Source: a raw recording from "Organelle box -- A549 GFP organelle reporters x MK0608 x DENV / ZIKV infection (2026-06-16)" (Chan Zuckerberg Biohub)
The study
Live A549 human lung adenocarcinoma cells, each well carrying one GFP organelle marker and one mCherry virus reporter, are imaged with or without dengue or Zika virus, and with the antiviral MK-0608 (blocks viral genome replication) or its solvent DMSO.

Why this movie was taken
It is one of 9 fields of the uninfected, drug-treated control (MK-0608, 30 µM), for comparison with uninfected DMSO and dengue-infected wells. Top left: GFP-TOMM20 (mitochondrial outer membrane), a maximum projection that may not span the cells' whole depth. Top right: label-free phase, one plane. Bottom left: mCherry reporter pAL40, a dengue infection sensor; from general knowledge, such sensors are anchored in the endoplasmic reticulum and move into the nucleus once cut by viral protease. Bottom right: merge, GFP green, mCherry magenta. Spinning-disk confocal, 0.353 µm per pixel; fluorescence reduced in size, gamma 0.7, fixed contrast, brightest parts can saturate. Only 4 frames, at 0, 6, 12 and 18 h after the first; cells can move, divide or detach unseen between them. No correction for bleaching, drift or focus. Nobody chose this field for what it shows.

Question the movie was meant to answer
In uninfected cells given MK-0608, do mitochondrial shape and distribution, sensor location, or cell number and form change over 18 h, or not?

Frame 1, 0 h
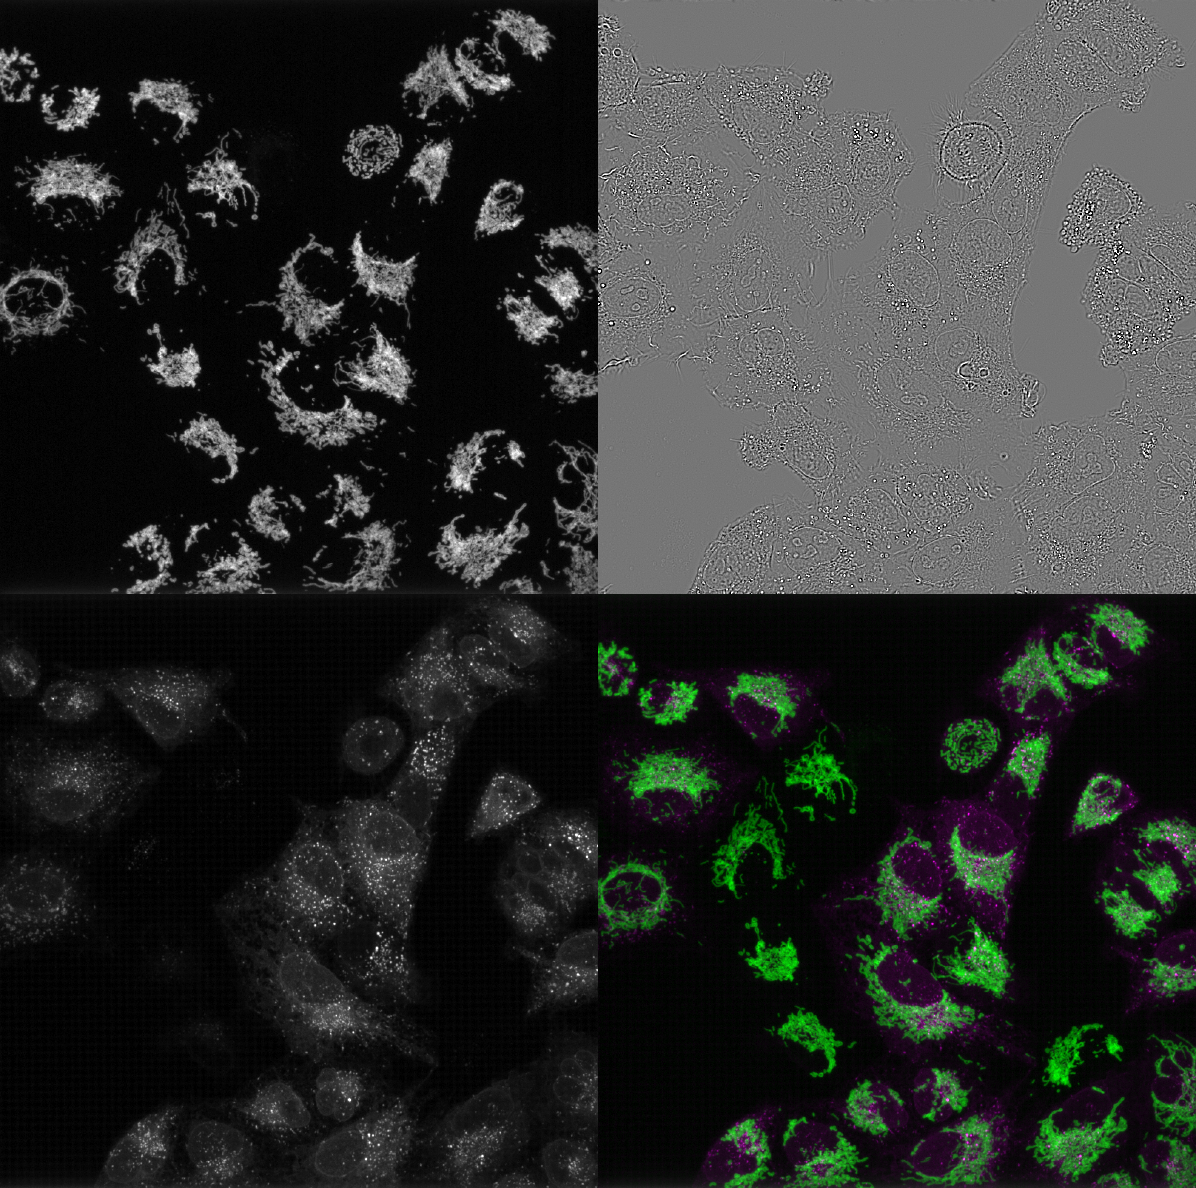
These A549 lung epithelial cells carry mitochondria that constantly fuse, divide and travel along microtubules, with GFP-TOMM20 marking their outer membrane. Their second reporter, pAL40, is probably held on ER membranes until dengue protease cuts it and a fragment enters the nucleus. MK-0608 is a nucleoside analogue aimed at the viral polymerase. With no virus here, the test is whether the drug itself disturbs the host: in biochemical work, mitochondrial RNA polymerase could use related 2'-C-methyl nucleotides, which then stopped elongation [PMC3499576], so mitochondria are a sensible place to look.

At this first time point most cells are spread, in contact with neighbours, and well supplied with tubular mitochondria, though about a fifth of the surface is still bare. In many cells the network forms a crescent on one side of the nucleus, probably around the microtubule-organizing centre, with a few tubules reaching outward. A few cells along the lower and upper-left edges already hold shorter, thicker pieces. One cell has rounded up, with thin fibres still around its edge and its mitochondria in short separate pieces around a clear centre. It is probably in mitosis, when mitochondria are known to fragment [PMC3542011].

The sensor lies in the cytoplasm and around nuclei. Many nuclei are dimmer than the cytoplasm around them, but in several lower cells the nucleus is already brighter than the thin outer cytoplasm, so some nuclear signal is part of the baseline. The bright puncta may be lysosomes or aggregates. Several cells with clear mitochondria show almost no sensor, so expression is uneven and they cannot report on cleavage.

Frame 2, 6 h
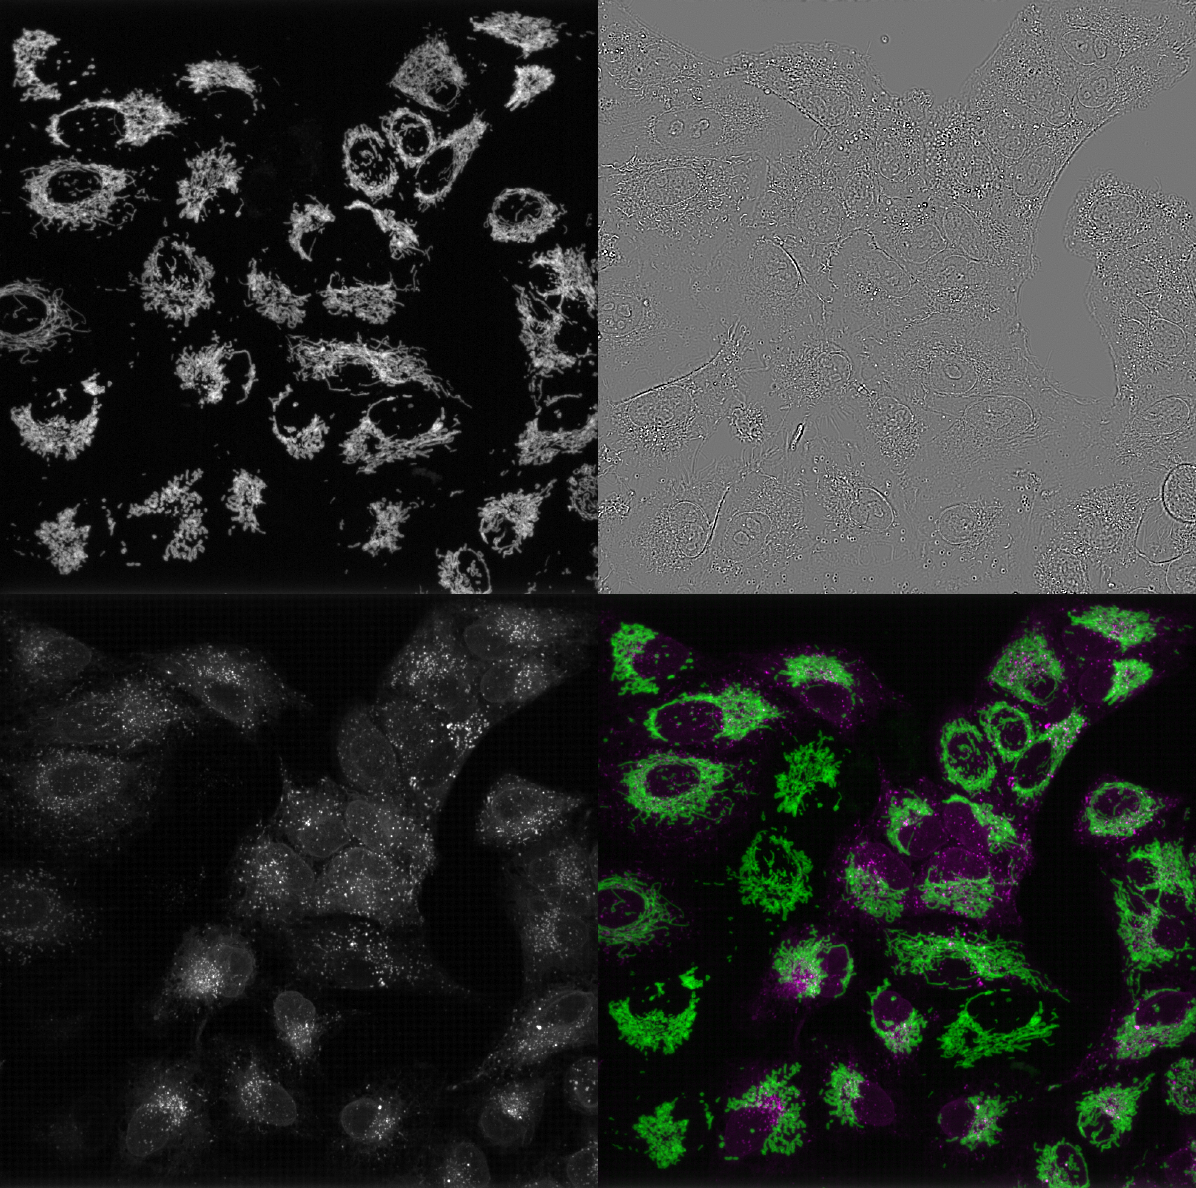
The A549 cells stay motile and are probably still dividing under MK-0608. They have moved into the bare patch at the lower left and regrouped, so that the uncovered surface has fallen from about a fifth of the field to under a tenth and many cells can no longer be matched with their earlier selves. Where the rounded cell sat, two adjacent cells now have ring-like mitochondrial networks around their nuclei. They are probably its daughters, with mitochondria fusing again after mitosis, though the division itself fell between frames. Another cell has rounded up at the right edge, possibly entering mitosis.

More cells now carry mitochondria around much of the nucleus. Some have long, aligned tubules, while a few near the bottom have shorter pieces, as a few edge cells did at 0 h. This mixture suggests ordinary remodelling with cell shape and cycle rather than a uniform drug effect, but only the DMSO wells can test that.

The sensor remains punctate near nuclei, and several lower cells still have nuclei as bright as, or brighter than, their thin outer cytoplasm. Because this was already so at 0 h and there is no virus, it is probably baseline nuclear signal or cell thickness, so a modest nuclear signal alone would not prove infection.

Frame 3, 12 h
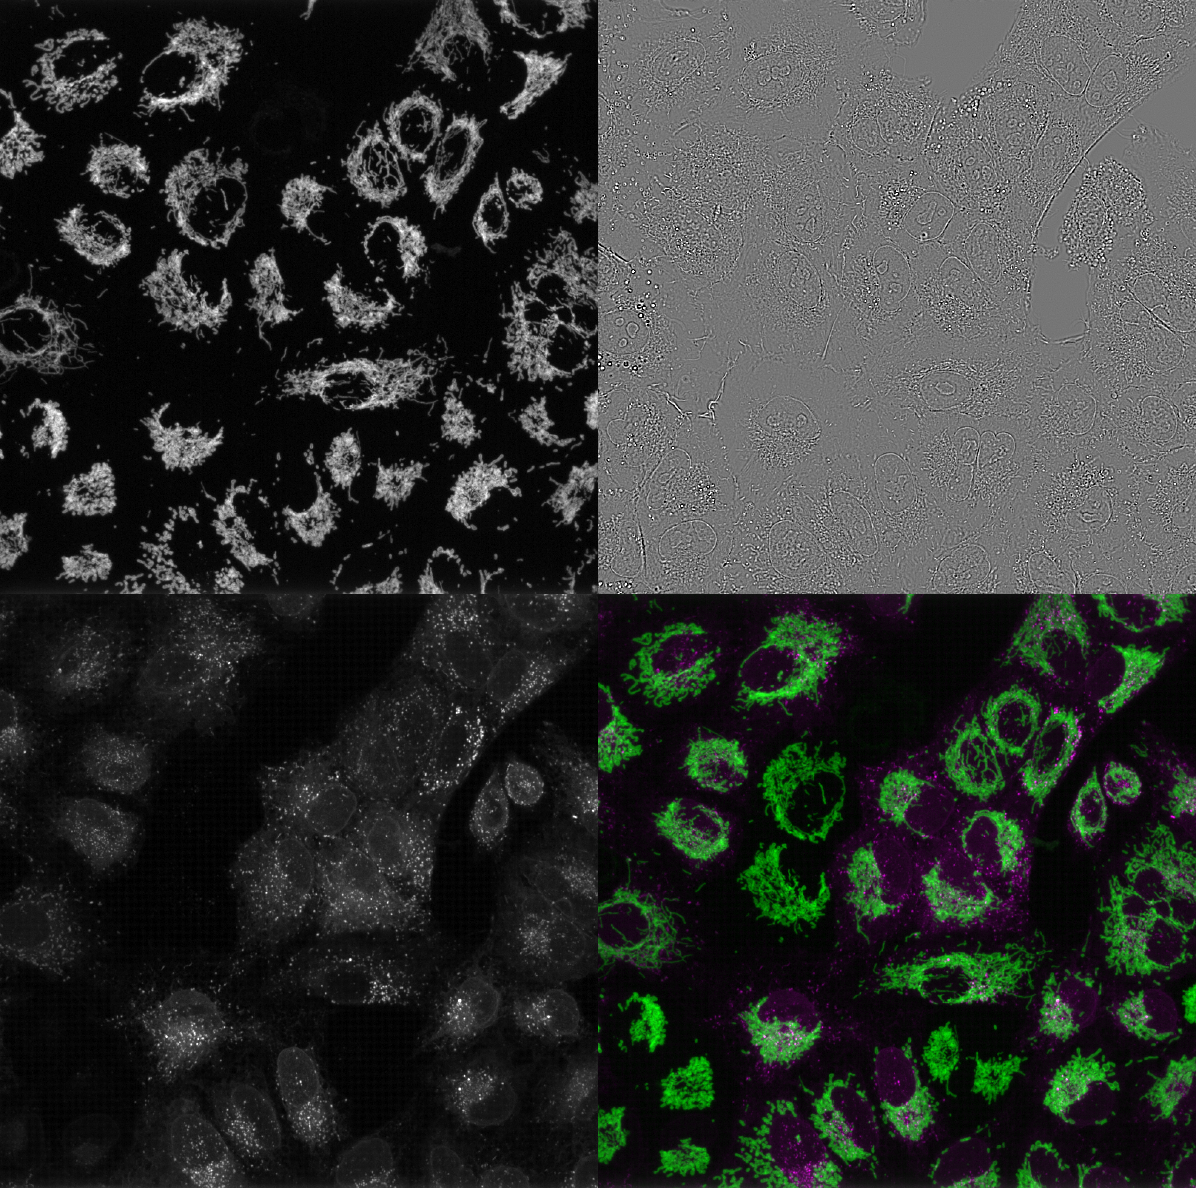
The A549 population keeps growing and spreading under MK-0608. Mitochondrial networks in view have risen from about 34 to about 45 by eye, and cells have closed over part of the bare channel on the right. Beside it, two small, compact cells with ring-like networks sit where one larger cell was. They are probably daughters still respreading, although arrival from elsewhere is possible. Below the elongated central cell, one large sensor-poor cell has given way to two smaller sensor-poor cells whose nuclei lie side by side across a fresh-looking border, which makes division likely. The rounded cell at the right edge is no longer seen, and its fate is unknown.

The elongated cell and the probable daughters noted at 6 h keep their tubular networks, so six more hours of drug have not broken them up. Shorter, thicker pieces occur mainly in some lower cells, as before, so a mild effect there cannot be excluded. One cell at the left edge has become clearly richer in refractile vesicles, perhaps lipid droplets or vacuoles. Its mitochondria remain long and tubular, so this possible sign of stress has not disturbed the network.

The sensor remains mostly punctate around nuclei, with faint nuclear rims in the central island fitting ER anchoring. Some lower nuclei still match or exceed their outer cytoplasm, with no population-wide shift.

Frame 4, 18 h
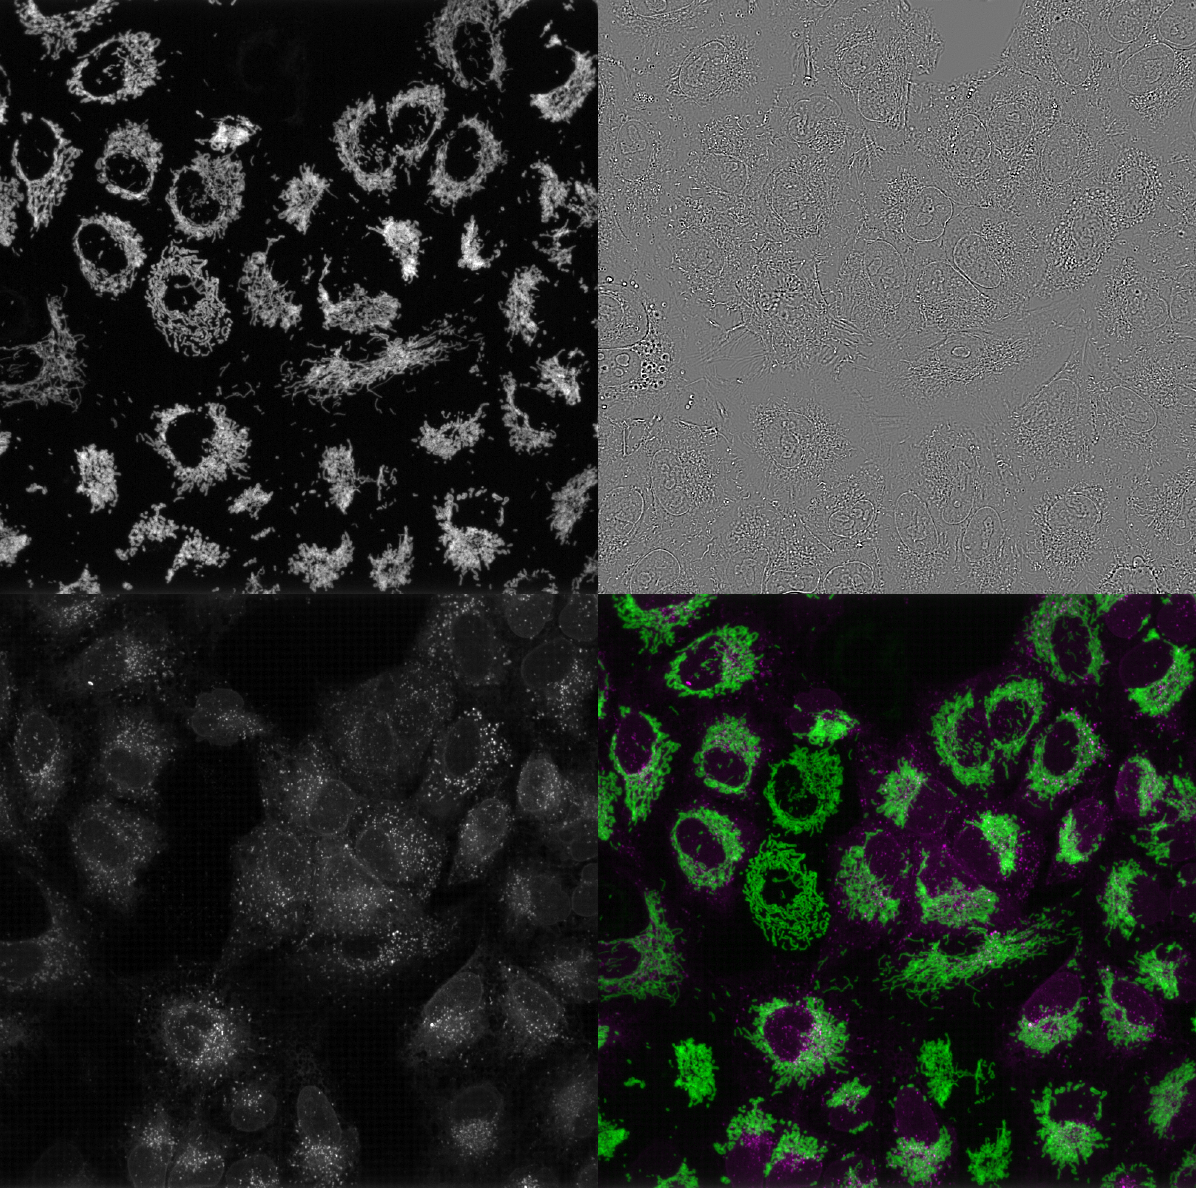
The A549 cells finish 18 h of MK-0608 as a spread, more continuous layer. Cells have largely closed the right-hand channel, leaving a bare patch near the top. The two compact cells beside it now look broader, with one-sided mitochondria instead of rings, supporting the idea of daughters respreading.

The sensor-poor cell at left centre is probably entering mitosis. Its nuclear outline and nucleoli, clear at 12 h, have given way to coarse granules that may be condensing chromosomes, and its crescent of mitochondria has loosened into well-separated tubules all round that area. A sensor-bright cell below also turns its crescent into a ring, but without those changes, probably as microtubule transport follows its changing shape. The elongated cell keeps long, aligned tubules. Near the top bare patch, one cell holds a tight, very bright clump of mitochondria in the hollow of a lobed nucleus or cluster of small nuclei, possibly the result of a faulty division. Short, thick pieces persist in some lower cells without visibly spreading through the population, so there is no sign of general fragmentation or collapse, though morphology cannot reveal respiratory function.

The sensor stays punctate around nuclei, with some lower nuclei still bright, arguing against a progressive shift. The vesicle-rich cell at the left edge has gained more refractile vesicles yet keeps long tubules, an isolated stress candidate. Subtle drug effects still need the DMSO comparison.

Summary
A549 cells keep their mitochondria as a network that fuses, divides and travels on microtubules, so its layout follows cell shape and cycle. GFP-TOMM20 marks its outer membrane. At 0 h most networks were tubular, often as one-sided crescents, while one rounded cell, probably in mitosis, held short separate pieces. By 6 h two neighbouring cells with ring-like networks occupied its place, probably daughters that had re-fused their mitochondria. Cells also moved into the lower-left bare patch. By 12 h more cells were in view, cells were closing the right-hand channel, a sensor-poor cell had probably divided, and one left-edge cell had become rich in vesicles. Two small, compact cells beside the channel looked like recent daughters, and were broader by 18 h, when the layer was nearly continuous. Between 12 and 18 h one crescent became a ring, and a sensor-poor cell lost its nuclear outline while its mitochondria dispersed, probably entering mitosis. The elongated central cell kept long tubules from 6 h onward. The pAL40 sensor stayed punctate near nuclei, with nuclear signal in some lower cells from the start.

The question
The movie answers partly. Mitochondrial layout changed cell by cell, but the networks did not generally fragment or collapse: tubules persist in all four frames, and shorter, thicker pieces, present in a few cells from 0 h, did not visibly spread. Two uninfected DMSO fields show by eye the same mixture of crescents, rings, short pieces and lobed nuclei. Sensor location showed no population-wide shift. Some lower nuclei exceeded their outer cytoplasm at every time, but in an infected DMSO field many nuclei became at least four times brighter than the brightest sampled here, so this is not the cleavage response. Cell number rose, from roughly 33 mitochondrial networks at 0 and 6 h to roughly 45 at 12 and 18 h by eye; division and migration both could contribute, and cells with almost no TOMM20 signal are not counted. Bare surface fell from about 20% to 1%, and in the DMSO fields from about 19% and 30% to 4% and 5%, so covering of the surface was not visibly slower with drug. Widespread death was not seen. Each condition here is one well, and mitochondrial length was not reliably measurable, so subtle effects on mitochondria or on division rate remain open.

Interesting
1. In the central island, mitochondria often lie on the outer side of the nucleus, away from the shared centre (6, 12, 18 h). Cell contacts may orient the centrosome and microtubules outward. I am moderately sure of the pattern, unsure of the cause. Label centrosomes, measure their angles to contacts, and disrupt E-cadherin.

2. Sensor-poor cells with clear mitochondria neighbour one another at left centre, and two replaced one lower down by 12 h. Reporter silencing may be inherited within clones. The uneven expression is clear; inheritance is a guess. Track lineages at short intervals, then re-sort or sequence sensor-poor clones.

3. Some uninfected nuclei are as bright as, or brighter than, their outer cytoplasm from 0 h onward, though far below infected nuclei. The cause could be slight protease-independent cleavage, leaky ER anchoring, or simply thicker nuclei in thin cells. I am fairly sure of the signal, not its cause. Compare an uncleavable sensor, a nuclear dye with z-stacks, and a blot for cleaved fragments.

